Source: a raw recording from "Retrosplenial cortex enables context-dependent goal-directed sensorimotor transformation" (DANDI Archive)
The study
Thirsty head-fixed mice learn to lick for water within 1 s of a 3 ms deflection of one whisker, rewarded only while one of two background noises plays (they alternate every 20 trials). Licking after a 10 ms tone is always rewarded. The authors ask how context changes the flow of cortical activity from sensation to movement.

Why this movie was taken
One of many task recordings, not chosen for its content. Awake mouse PB175; left dorsal cortex through the cleared skull, widefield, single cells not resolved. jRGECO1a (line inferred): brighter means more neuronal population calcium, but blood volume and movement also alter brightness. One dF/F panel, each pixel's 25th percentile subtracted, -2.4% (black) to +8.5% (white); no haemodynamic, motion or bleaching correction. Anterior right, lateral up, midline at bottom; top right corner is outside the brain. 200 frames, 0.15 s each (15 raw frames averaged), 27.8 µm raw pixels, enlarged 2x. Pink noise (whisker rewarded). Whisker at 2.9 s (first lick ~3.2 s, water) and 9.6 s (lick ~9.8 s, water); no-stimulus trial 18.5 s, no lick response; tone 29.8 s. Approximate atlas positions (x,y %): whisker S1 (36,42), whisker S2 (34,26), tongue/jaw S1 (61,41), tongue/jaw M1 (74,52), whisker M1/M2 (70,81), retrosplenial (43,90).

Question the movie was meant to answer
Does cortical fluorescence change around whisker stimuli, licking and the no-stimulus trial, and if so where and when?

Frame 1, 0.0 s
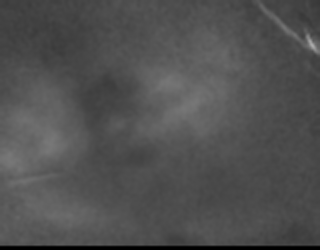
This is the left dorsal cortex of an awake mouse, where sensory and motor areas are linked by fast cortico-cortical and thalamic loops. A whisker deflection normally excites brainstem, then thalamus, then whisker S1 and S2 within tens of milliseconds. Activity can then spread to whisker motor cortex and, if the mouse licks, to the tongue and jaw areas. jRGECO1a reports the summed calcium of many neurons and their processes. With 0.15 s frames, the first relay from S1 to S2 will probably merge, while the slower spread toward licking should be separable. In this rewarded context, the test is whether a brief touch becomes a widespread response, and how that compares with a trial without a stimulus.

Nearly 3 s before the first whisker stimulus, the cortex is active at a low, uneven level. Signal is modestly raised in posterior cortex, probably visual areas, and in the somatosensory cortex from just in front of whisker S1 to tongue/jaw S1. Whisker S1 itself is comparatively dim, and whisker motor and retrosplenial cortex are near baseline. This pattern probably reflects spontaneous activity or small uninstructed movements, though uncorrected blood volume could contribute. The sharp bright streaks at the brain's anterolateral edge and in posterior cortex are probably motion at vessel or tissue borders.

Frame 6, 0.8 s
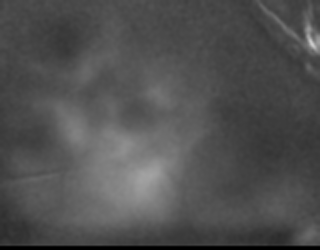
The cortex is reorganising its activity with no task stimulus, and the strongest drive now comes from medial parietal cortex, between whisker S1 and retrosplenial cortex. By position this is probably trunk/hindlimb S1 and neighbouring association cortex. Two foci appeared by 0.3 s, one here and one just in front of whisker S1. The medial focus dimmed slightly, then brightened and spread posteriorly and toward the midline between 0.6 and 0.8 s, as the anterior focus faded.

The broad posterior signal seen at the start shrank to a narrow band behind whisker S1. Most of whisker S1 stays comparatively dim, and frontal cortex shows only a faint medial rise.

The mouse may be shifting its posture or limbs, sending somatosensory feedback to body areas, though a spontaneous cortical wave would also fit. The fast, localised rise favours neuronal calcium over slower blood-volume change, but motion may contribute, since the streaks at the anterolateral edge also intensified. Stimulus responses will therefore begin from a shifting baseline.

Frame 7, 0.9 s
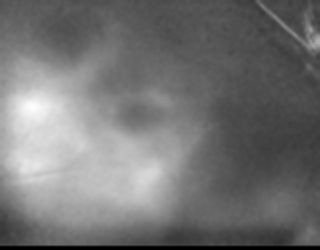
The posterior cortex has switched on abruptly without a task stimulus. Within one 0.15 s frame, the area behind whisker S1, probably primary and neighbouring visual cortex, goes from among the dimmer regions to the brightest. It peaks at a posterolateral focus with a weaker second focus nearer the midline. The medial parietal focus also strengthens, and the tissue between them rises, so visual and parietal areas are now co-active.

The new peaks lie away from the earlier parietal focus. This suggests separate recruitment, perhaps through shared thalamic or neuromodulatory drive, although a fast wave could cross the gap between frames. Limb feedback alone now explains the pattern less well. A spontaneous visual-parietal event, or an unrecorded movement or visual input, is plausible.

So large and sudden a rise favours neuronal calcium over blood volume. The cortex just in front of whisker S1 stays comparatively dim, and most of frontal cortex rises only slightly, so the activation is not cortex-wide.

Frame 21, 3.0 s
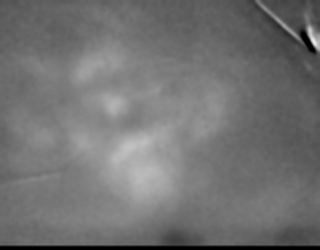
Whisker S1 and S2 are now responding, about 0.1 s after the deflection and just before the first lick. Both brighten as compact patches, whisker S1 by about 3 percentage points over the previous frame, the largest gain anywhere. This fits thalamic input to the whisker's S1 column and its relay to S2, merged at this frame rate. Faint patches already marked these sites before the stimulus, so only the increment can be evoked.

The rest of dorsal cortex rises too, by about 2 points. Retrosplenial, whisker motor and medial parietal cortex gain 2.5-2.7, tongue/jaw S1 and M1 least. In a delayed whisker-licking task, touch excited S1 and S2 and then briefly lowered tongue/jaw activity (PMC8285666); here the mouth areas merely lag. The wider rise may be early spread, preparation for licking or recovery from a dip at 2.9 s.

Earlier, medial parietal cortex rose just before visual cortex, and both passed the display ceiling. Visual cortex did so at 1.1-1.3 s and had halved by about 1.9 s; medial parietal cortex stayed there until about 2.0 s and had lost two thirds by 2.7 s. The brain edge shifted during this period, so sustained body movement may have driven it. The touch thus arrived as cortex quietened from a larger event.

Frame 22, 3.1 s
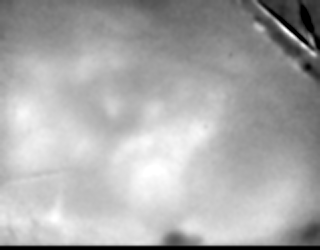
The whisker response has become a near cortex-wide activation within one 0.15 s frame, around the first lick (~3.2 s). Whisker S1 and S2 are still visible but no longer dominate. The largest signals are now in medial parietal and probable limb/trunk S1, a band running forward to the medial side of tongue/jaw S1, and posterior visual cortex. Retrosplenial and medial frontal cortex, including whisker M1/M2, add a further 4 percentage points to the rise that began one frame earlier, whereas tongue/jaw M1 and lateral frontal cortex add only about 2.

Touch probably triggers this spread through cortico-cortical and thalamic loops, with movement commands, body feedback and arousal adding to it. In a delayed whisker-licking task, widespread dorsal activity also largely followed anticipatory movements (PMC8285666). The frame probably straddles lick onset, so cause and consequence cannot be separated. Visual and parietal areas were also co-active at 0.9 s without a stimulus, so their recruitment is not specific to touch.

The anterolateral edge shifts strongly, suggesting movement that could add to the diffuse brightening; the regional differences favour a neuronal contribution.

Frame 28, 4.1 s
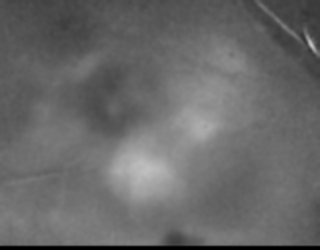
Tongue/jaw S1 has become the leading cortical focus during licking and then fallen quiet, so activity has moved from touch to the mouth. Its compact patch emerges at 3.3 s, just after the first lick, is strongest at 3.6-3.8 s and is lost by 4.1 s. That timing suggests feedback from tongue, jaw and water contact, though motor input could contribute. Tongue/jaw M1 forms no comparable focus.

Whisker S1 drops from 3.3 s into a dim zone around a faint residual centre. Local inhibition or reduced excitatory drive could explain this, as could blood-volume change. Visual cortex fades steadily, while medial frontal and midline cortex stay raised to about 3.6 s, then decline.

At 3.9 s the medial parietal, probable limb/trunk area rebrightens as tongue/jaw S1 fades. It remains strongest at 4.1 s, with a weaker focus just medial to tongue/jaw S1, possibly forelimb S1. The brain-edge displacement relaxes at the same moment, so the mouse is probably pausing its licking or shifting its body.

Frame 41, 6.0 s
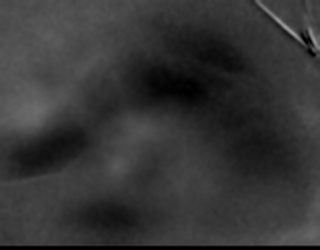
The cortex leaves the lick-related state, first settling into even, low activity and then dipping in patches. The medial parietal, probable limb/trunk area has a second peak at 4.3 s, with the strip running forward to the probable forelimb focus. Both have largely collapsed by 4.7 s, while weak activity near tongue/jaw S1 outlasts them, and by 5.4 s most areas look alike.

From about 5.5 s, activity drops sharply in visual cortex, then more moderately in retrosplenial cortex. By 6.0 s the deepest trough lies between whisker S1 and tongue/jaw S1, extending toward lateral frontal cortex, while part of visual cortex has recovered. Medial parietal cortex brightens briefly at 5.7-5.9 s and stays relatively spared.

These shifting troughs, visual first and frontal later, resemble the alternation of active and silent states described in sensory cortex during resting wakefulness (PMC5401891), when excitatory drive lapses. Delayed blood-volume change may contribute, but such fast, regional drops favour reduced firing, which calcium alone cannot show to be complete. The nearly unchanged brain edge argues against motion, and the mouse is probably still.

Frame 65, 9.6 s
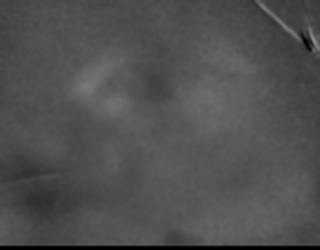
Before the second touch, cortical areas alternate between raised and reduced activity, then settle into a more even state. By 6.6 s midline and much of frontal cortex have recovered, while the trough between whisker S1 and tongue/jaw S1 lasts until about 6.8 s; a compact whisker S1 spot appears beside it without touch. At 7.2 s a focus marks its former posterior edge as retrosplenial cortex dips. Visual cortex is broadly raised at 7.2 s, yet reaches the display floor at 7.8-7.9 s. By 8.4 s that has largely refilled and medial frontal cortex is raised. A posterolateral focus is prominent from 8.1 to 8.7 s, about 0.5 mm from the atlas auditory site, so temporal association or lateral visual cortex would also fit.

Such reversals support locally timed up and down states in quiet wakefulness. The fairly stable brain edge argues against large movements, though slow blood-volume change may contribute.

At 9.6 s, as the whisker stimulus arrives, whisker S1 brightens by about 1.9 percentage points against 0.5 across cortex. Only the first touch gave a local S1 rise this sharp, so an early evoked response is likely, although the spot also came and went at 6.6, 8.4 and 9.2 s. The streak lateral to it, toward S2, was already present from 9.2 s and gains less, so its evoked part is uncertain.

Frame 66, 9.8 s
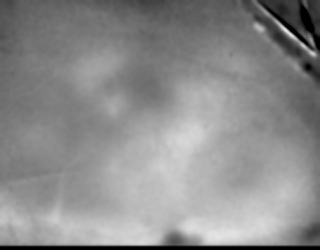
The second touch has also become a near cortex-wide activation within one 0.15 s frame, about when the mouse first licks. Whisker S1 and the S2 side persist as patches but gain less than medial cortex. The leading areas are now the probable forelimb/limb S1 just medial to tongue/jaw S1, whisker M1/M2 in medial frontal cortex, and the midline strip through retrosplenial cortex. Tongue/jaw M1 and the zone between whisker S1 and tongue/jaw S1 lag behind.

Repetition of this order on two rewarded trials supports a link to the touch-lick sequence. Visual cortex rises less than on the first trial, so its recruitment probably depends more on ongoing state. Whisker signals probably engage frontal and limb circuits through cortico-cortical and thalamic loops, with movement and arousal adding drive, but lick cause and consequence still overlap.

The brain edge jumps again, so motion probably inflates the diffuse rise and midline streaks; blood volume is generally too slow for this onset.

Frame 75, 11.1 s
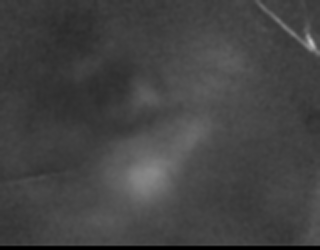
The cortex repeats the mouth-then-body sequence of the first rewarded trial, then quietens. Tongue/jaw S1 emerges just after the first lick and is strongest at 10.2-10.5 s, about 0.4-0.7 s later, as before. This repeatability strengthens the link to licking. In a separate recording of this mouse, a lick without touch or water raised the same area, so tongue and jaw feedback or motor input may suffice, with water adding to it. The probable forelimb S1 focus shares the early peak at 10.2 s but fades by 10.5 s, and tongue/jaw M1 again forms no comparable focus.

As tongue/jaw S1 declines at 10.7 s, the medial parietal, probable hindlimb/trunk area rises with the strip toward forelimb S1, and is strongest at 10.8 s. The brain-edge displacement relaxes over the same frames, so this probably reflects a postural shift as licking pauses. A similar focus at 0.8 s means it is not specific to licking.

Whisker S1 fades into a dim surround, and midline and medial frontal activity declines. By 11.1 s most cortex is near baseline and the parietal focus is fading; a small patch in front of whisker S1 is probably spontaneous.

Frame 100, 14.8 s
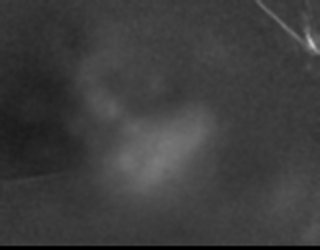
After licking, the cortex has returned to locally alternating activity, with visual cortex entering its longest trough so far. As the medial parietal focus disappears by 11.7 s, visual cortex is raised while retrosplenial cortex holds a trough. By 12.0 s visual cortex has dropped within about 0.3 s to the display floor, where it stays until about 12.6 s, so its true depth is hidden. It is mostly refilled by 12.9 s, last at its anteromedial part, then rebounds at 13.2 s together with the S2 side and the anterolateral edge of whisker S1, and is even again by 13.5 s.

Visual cortex also went from raised to trough between 7.2 and 7.8 s. This repetition, now with a rebound, supports an up-to-down transition, in which excitatory drive lapses and then recovers. The steep, regional reversal favours reduced firing over blood volume.

Small foci then shift around whisker S1 without a touch, including one on its anterolateral side at 14.3 s. The probable forelimb and hindlimb/trunk S1 areas rise together at 14.5-14.7 s, strongest near forelimb S1, and are already declining at 14.8 s as visual cortex dips mildly. The brain edge stays still, so spontaneous activity fits at least as well as a limb movement.

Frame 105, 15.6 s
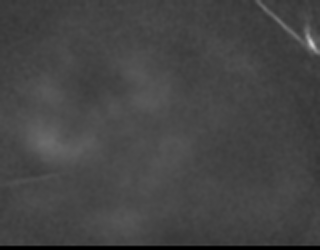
Activity passes from limb to visual cortex without a task stimulus, and the cortex then evens out. The probable hindlimb/trunk S1 signal drops sharply by 15.0 s, leaving a thinner band that extends through tongue/jaw S1 toward lateral frontal cortex. Visual cortex climbs out of its mild trough at 15.2 s around a medial focus, is strongest by about 15.3-15.5 s, and remains a crescent at 15.6 s. This rise is much weaker than the event near 0.9 s.

Meanwhile a shallow dim zone, at most about 0.7 percentage points below the cortical median, lies in front of and lateral to whisker S1 at 15.0-15.2 s and around its lateral and posterior side at 15.3 s, then refills. This may be a brief local loss of excitatory drive around whisker S1, but the dip is too shallow and its shift too small to show that it travels.

The brain edge barely moves, so sustained movement is unlikely. A brief limb adjustment could have started the limb signal, but the sequence fits spontaneous activity better, and its speed argues against blood volume alone.

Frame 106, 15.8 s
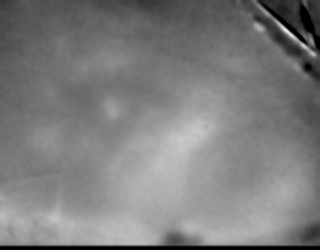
The cortex has switched on almost everywhere within one 0.15 s frame, with no task stimulus, from a nearly even state. The strongest rises run from the probable hindlimb/trunk area to forelimb S1, just medial to tongue/jaw S1, and through midline retrosplenial cortex and whisker M1/M2. Lateral cortex and tongue/jaw M1 gain less, and visual cortex keeps only a weak focus.

Compact patches also stand out at whisker S1 and near S2, although no deflection was delivered. The mouse probably began moving on its own, perhaps shifting its limbs with whisking, so motor commands, body and whisker feedback and arousal recruit these areas together. An unreported lick is possible. The brain edge jumps strongly, supporting movement but also inflating the diffuse and midline signal; blood volume should be too slow.

This resemblance to 9.8 s weakens my earlier link to the touch-lick sequence: the broad medial pattern, and even S1/S2 patches, can occur without the task touch.

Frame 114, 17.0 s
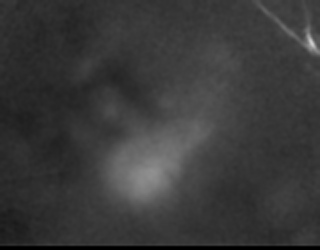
The cortex runs through the mouth-then-body sequence again, this time without a task stimulus or reported lick. Tongue/jaw S1 emerges at 15.9 s, stays prominent to 16.4 s and is lost by 16.5 s. A weaker lateral frontal patch outlasts it, while tongue/jaw M1 again forms no focus. The mouse probably made a short spontaneous lick or jaw movement, so the mouth signal does not depend on the whisker touch and probably does not need water.

As the mouth focus disappears, the probable hindlimb/trunk area peaks at 16.5 s, about 0.7 s after onset compared with 1.0-1.2 s on the rewarded trials, which fits a shorter movement bout. The brain-edge displacement again relaxes just then, favouring a postural shift as movement ends.

Visual cortex drops by 16.2 s, and midline and medial frontal activity decline more gradually. By 17.0 s most cortex is quiet, whisker S1 keeps a faint centre in a dim surround, and the limb focus is fading.

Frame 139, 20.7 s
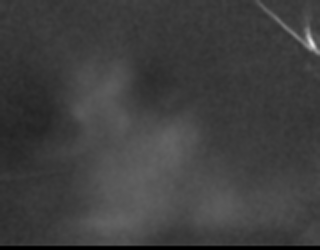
The cortex passes the no-stimulus trial (18.5 s) inside a deep, shifting trough, with no sign of the touch-lick sequence. The limb focus is gone by 17.3 s, while a visual focus appears. The trough starts in retrosplenial cortex (17.6-17.9 s), crosses the area medial to whisker S1 at 18.0 s and covers most of anterior somatosensory and frontal cortex by 18.2-18.3 s. It is deepest at 18.6 s, when about 15% of the imaged cortex, including tongue/jaw S1 and M1, sits at the display floor. By 18.9 s, a delay at which tongue/jaw S1 was prominent after touch, it is shrinking back toward whisker S1, while the hindlimb/trunk area and midline are raised. The brain edge shows no large jump, so the mouse probably stayed fairly still.

The trough resembles that at 6.0 s, also about 3 s after a bout, so delayed blood volume may contribute; refilling by 19.3-19.5 s favours a brief lapse in firing.

Whisker S1 forms a compact focus at 19.8 s without touch, and a weaker trough returns between it and tongue/jaw S1 at 20.2-20.4 s. By 20.7 s limb, retrosplenial and whisker M1/M2 signals rise as visual cortex dips, probably spontaneously.

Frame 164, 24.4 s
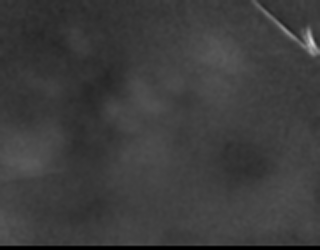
The cortex alternates between two patterns without a task stimulus, and small movements accompany part of one. In that pattern the probable hindlimb/trunk area, its strip toward forelimb S1 and medial frontal cortex rise together: moderately at 20.9 s, strongly at 21.8-22.1 s, and moderately at 23.9 s with a compact whisker S1 spot. The brain edge jumps at 22.1 s, as the limb signal peaks, and again at 24.2-24.3 s with a weaker limb and midline rise. A focus beside tongue/jaw S1 follows at 22.2 s and another appears at 24.3 s, so brief limb and mouth movements are likely. Limb activity was already high at 21.8 s, before the edge jump, so limb precedes mouth, the reverse of the licking bouts, and a limb signal need not mark the end of licking.

In the other pattern, from 22.5 to 23.7 s, limb areas are mostly quiet while visual cortex is raised, at first with lateral frontal cortex and tongue/jaw S1, and retrosplenial cortex falls into a trough at 22.9 s. By 24.4 s most areas are nearly even.

Local troughs also appear in medial visual cortex and in front of whisker S1 at 23.3 s, and between tongue/jaw M1 and whisker M1/M2 at 24.4 s. These fast reversals fit shifting excitatory drive better than blood volume alone.

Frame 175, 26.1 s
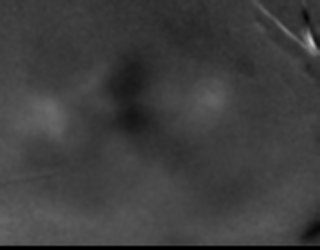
A lapse in cortical activity begins in lateral frontal cortex and spreads medially and back toward whisker S1, without a task stimulus. Beforehand, at 24.8 s, lateral frontal cortex and tongue/jaw S1 are broadly raised, with a compact focus between whisker S1 and tongue/jaw S1. Visual cortex then takes over, strengthening from 25.1 s and peaking near 25.5 s.

By 25.5 s a deep trough spans lateral frontal cortex and tongue/jaw M1, where signal was near even 0.3 s earlier. At 25.8 s it reaches back toward whisker S1 while tongue/jaw S1 persists as a weak island. By about 26.0 s tongue/jaw M1 and probable forelimb S1 are both 2 percentage points below baseline, around a compact active focus in front of whisker S1. One frame later, at 26.1 s, frontal cortex has largely refilled, tongue/jaw S1 has brightened, and the deepest trough lies at the front of whisker S1.

A spreading down state could give this order, with excitatory drive failing and recovering locally. Its deepest point jumps between frontal and mouth areas rather than advancing steadily, so separate lapses fit as well. The rapid refilling argues against blood volume alone. The brain edge shifts at 26.1 s, so a small jaw movement may contribute to the recovering mouth signal.

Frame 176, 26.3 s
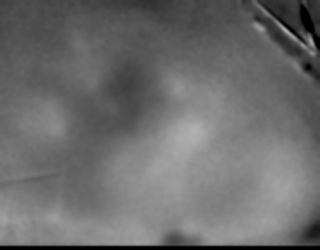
The cortex switches on broadly within one 0.15 s frame, again without a task stimulus, and the whisker area is the clearest exception. The largest rises are in probable forelimb S1, just medial to tongue/jaw S1, in the band running back from it toward the hindlimb/trunk area, in anterior medial frontal cortex and along the midline through retrosplenial cortex. Visual cortex gains little beyond its earlier focus.

The mouse has probably started a spontaneous movement, with motor commands, limb feedback and arousal recruiting these areas together, as at 15.8 s. The strong jump of the brain edge supports this, but motion also inflates the diffuse and midline signal.

Unlike at 15.8 s, whisker S1 and S2 show no compact patches. The trough at the front of whisker S1 brightens but remains the darkest part of the central cortex, so it may still be recovering from the down state or lack whisker input. Whisker-area patches are therefore not a fixed part of the broad movement-like pattern.

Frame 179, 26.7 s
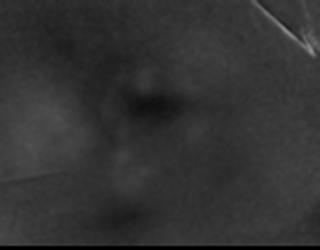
The broad activation proves brief: most of it is gone within about 0.3 s, and local lapses follow. At 26.4 s a compact focus stands out beside tongue/jaw S1, on its side nearer whisker S1, as the limb band and medial frontal cortex already fade. It is nearly lost by 26.6 s, so the mouse probably made a short orofacial twitch rather than a licking bout. The hindlimb/trunk area shows no late rise this time, only weak remnants, so the body phase does not always follow the mouth signal.

The brain-edge displacement relaxes as the diffuse signal collapses, which strengthens the case that motion inflated the 26.3 s rise. The visual focus outlasts both, fading only at 26.7 s, so it probably reflects ongoing activity begun before the movement.

Whisker S1 keeps a faint centre in a dim surround. By 26.7 s the deepest trough lies between whisker S1 and tongue/jaw S1, next to where the focus was, with another near retrosplenial cortex. Local inhibition or withdrawn excitatory drive could produce these fast drops.

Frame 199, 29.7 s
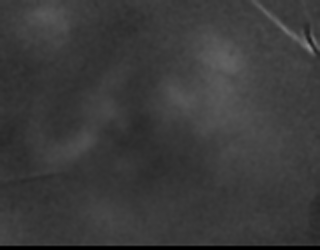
The cortex runs another lapse that starts in the mouth areas, then settles into weak mixed activity just before the tone. Visual cortex rebrightens at 26.9-27.0 s, but by 27.2 s its medial part and posterior retrosplenial cortex are low, as a focus between whisker S1 and tongue/jaw S1 extends toward lateral frontal cortex.

From 27.6 s a deep trough covers tongue/jaw S1, reaching toward tongue/jaw M1, as visual cortex becomes strongly active. It is deepest at 27.9 s, when nearly a tenth of the imaged cortex sits at the display floor. It has weakened by 28.2 s, with whisker M1/M2 raised, deepens again between the two S1 areas at 28.5 s, and by 28.7 s covers the whisker S1/S2 region while lateral frontal cortex has recovered. An active focus marks that region first, at 28.1-28.2 s. This front-to-back order fits a travelling down state better than blood volume alone, although the partial refilling would also fit two lapses.

A posterolateral focus, possibly temporal or auditory, peaks at 29.4 s and is fading by 29.7 s, when lateral frontal cortex, tongue/jaw S1 and a visual arc are modestly raised. It precedes the tone, and a similar one at 8.4 s had none, so it is spontaneous. Small brain-edge changes suggest only slight movement.

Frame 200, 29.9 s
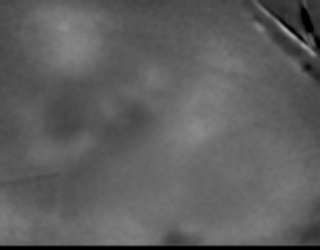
The tone appears to recruit auditory cortex as the whole dorsal cortex switches on, about 0.1 s after the 29.8 s sound. The posterolateral focus, probably auditory or temporal association cortex, becomes the strongest signal. It grows well beyond the faint patch at 29.7 s, and its centre moves anteromedially, so ongoing activity alone explains it less well, although one tone cannot prove it was evoked.

Probable forelimb S1, medial to tongue/jaw S1, also rises, with midline retrosplenial and medial frontal cortex including whisker M1/M2. Whisker S1 keeps only a faint centre beside a dim zone, and visual cortex holds a local trough.

The mouse is probably starting to move, perhaps to lick or startle: the brain edge jumps strongly, which also inflates the diffuse rise. Different sensory entries, whisker areas or auditory cortex, thus precede or accompany a similar broad pattern, which also occurred without stimuli at 15.8 and 26.3 s and so probably reflects movement and arousal more than the cue. The recording ends before any mouth phase.

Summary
The dorsal cortex of this awake mouse combines local sensory entry, broad movement-like activation and spontaneous local activity. Whisker touch normally reaches S1 and S2 through the thalamus, and cortical loops then engage motor and body areas. After the first touch, S1 and S2 brightened at 3.0 s with a weaker general rise, and most of dorsal cortex at 3.1 s, around the first lick. Tongue/jaw S1 followed (3.6-3.8 s), then medial parietal, probable hindlimb/trunk cortex (3.9-4.4 s). The second touch repeated this order at 9.6-10.8 s, although its S2 response was uncertain.

Similar broad activation arose without a task stimulus at 15.8 s, with mouth and limb phases, and briefly at 26.3 s; weaker limb-led rises came at 22.1 and 24.2 s. With the tone it came at 29.9 s, together with a probable auditory focus. The brain edge jumped in all of these, so movement and arousal probably drive much of the shared pattern. A visual and medial parietal event at 0.9-2.4 s, before any touch, was the largest in the clip. Between events, visual, limb and frontal areas alternated between raised activity and troughs, resembling local up and down states.

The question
Partly. Fluorescence changes around both whisker-lick trials: whisker S1 at 3.0 and 9.6 s (its two sharpest local rises), S2 at 3.0 s, near cortex-wide at 3.1 and 9.8 s, tongue/jaw S1 at 3.6-3.8 and 10.2-10.5 s, then probable hindlimb/trunk cortex at 3.9-4.4 and 10.8 s. The no-stimulus trial (18.5 s) shows no such sequence; it falls in a trough that deepens over frontal and mouth cortex at 18.6 s and refills by 19.3-19.5 s.

Two trials cannot separate touch from licking, since each 0.15 s frame spans much of that interval. The 15.8 s event, and an unrewarded lick without touch in another recording of this mouse, show that the broad pattern needs no whisker stimulus. In a calcium-insensitive control recording from another mouse, single-frame changes across cortex stayed below 1 percentage point, against about 3 here, but reached about 2 near the midline around a lick. Motion and blood therefore limit amplitudes, especially there. Without unrewarded-context trials the movie cannot test context.

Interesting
1. The probable hindlimb/trunk area peaks as tongue/jaw S1 fades and the brain edge relaxes (3.9-4.4, 10.8, 16.5 s). This could be feedback from a postural shift as a movement bout ends. Confidence is low: 26.3-26.7 s lacked the late rise, limb preceded mouth at 21.8-22.2 s, and in another recording of this mouse both areas rose together on two of three licking bouts. Body video, limb EMG and somatotopic mapping would test it.

2. Troughs spread, but in no fixed direction: from retrosplenial to frontal cortex and back toward whisker S1 (17.6-19.2 s), from visual to frontal (5.5-6.3 s), and from mouth areas toward whisker S1/S2 (27.6-28.7 s). They may be local down states during wakefulness. Confidence is moderate that activity drops, low that it propagates. Faster imaging with haemodynamic correction and multisite electrodes could separate waves from independent lapses; touches timed to troughs would show whether they alter detection.

3. Tongue/jaw S1 forms strong foci while tongue/jaw M1 forms none, even at 15.9-16.4 s without a reported lick. Sensory feedback may dominate this signal, and water seems unnecessary. Confidence is low, because M1 activity may be deep or diffuse and the atlas fit is approximate. Tongue video, dry licks, M1 recordings and sensory nerve block would help.

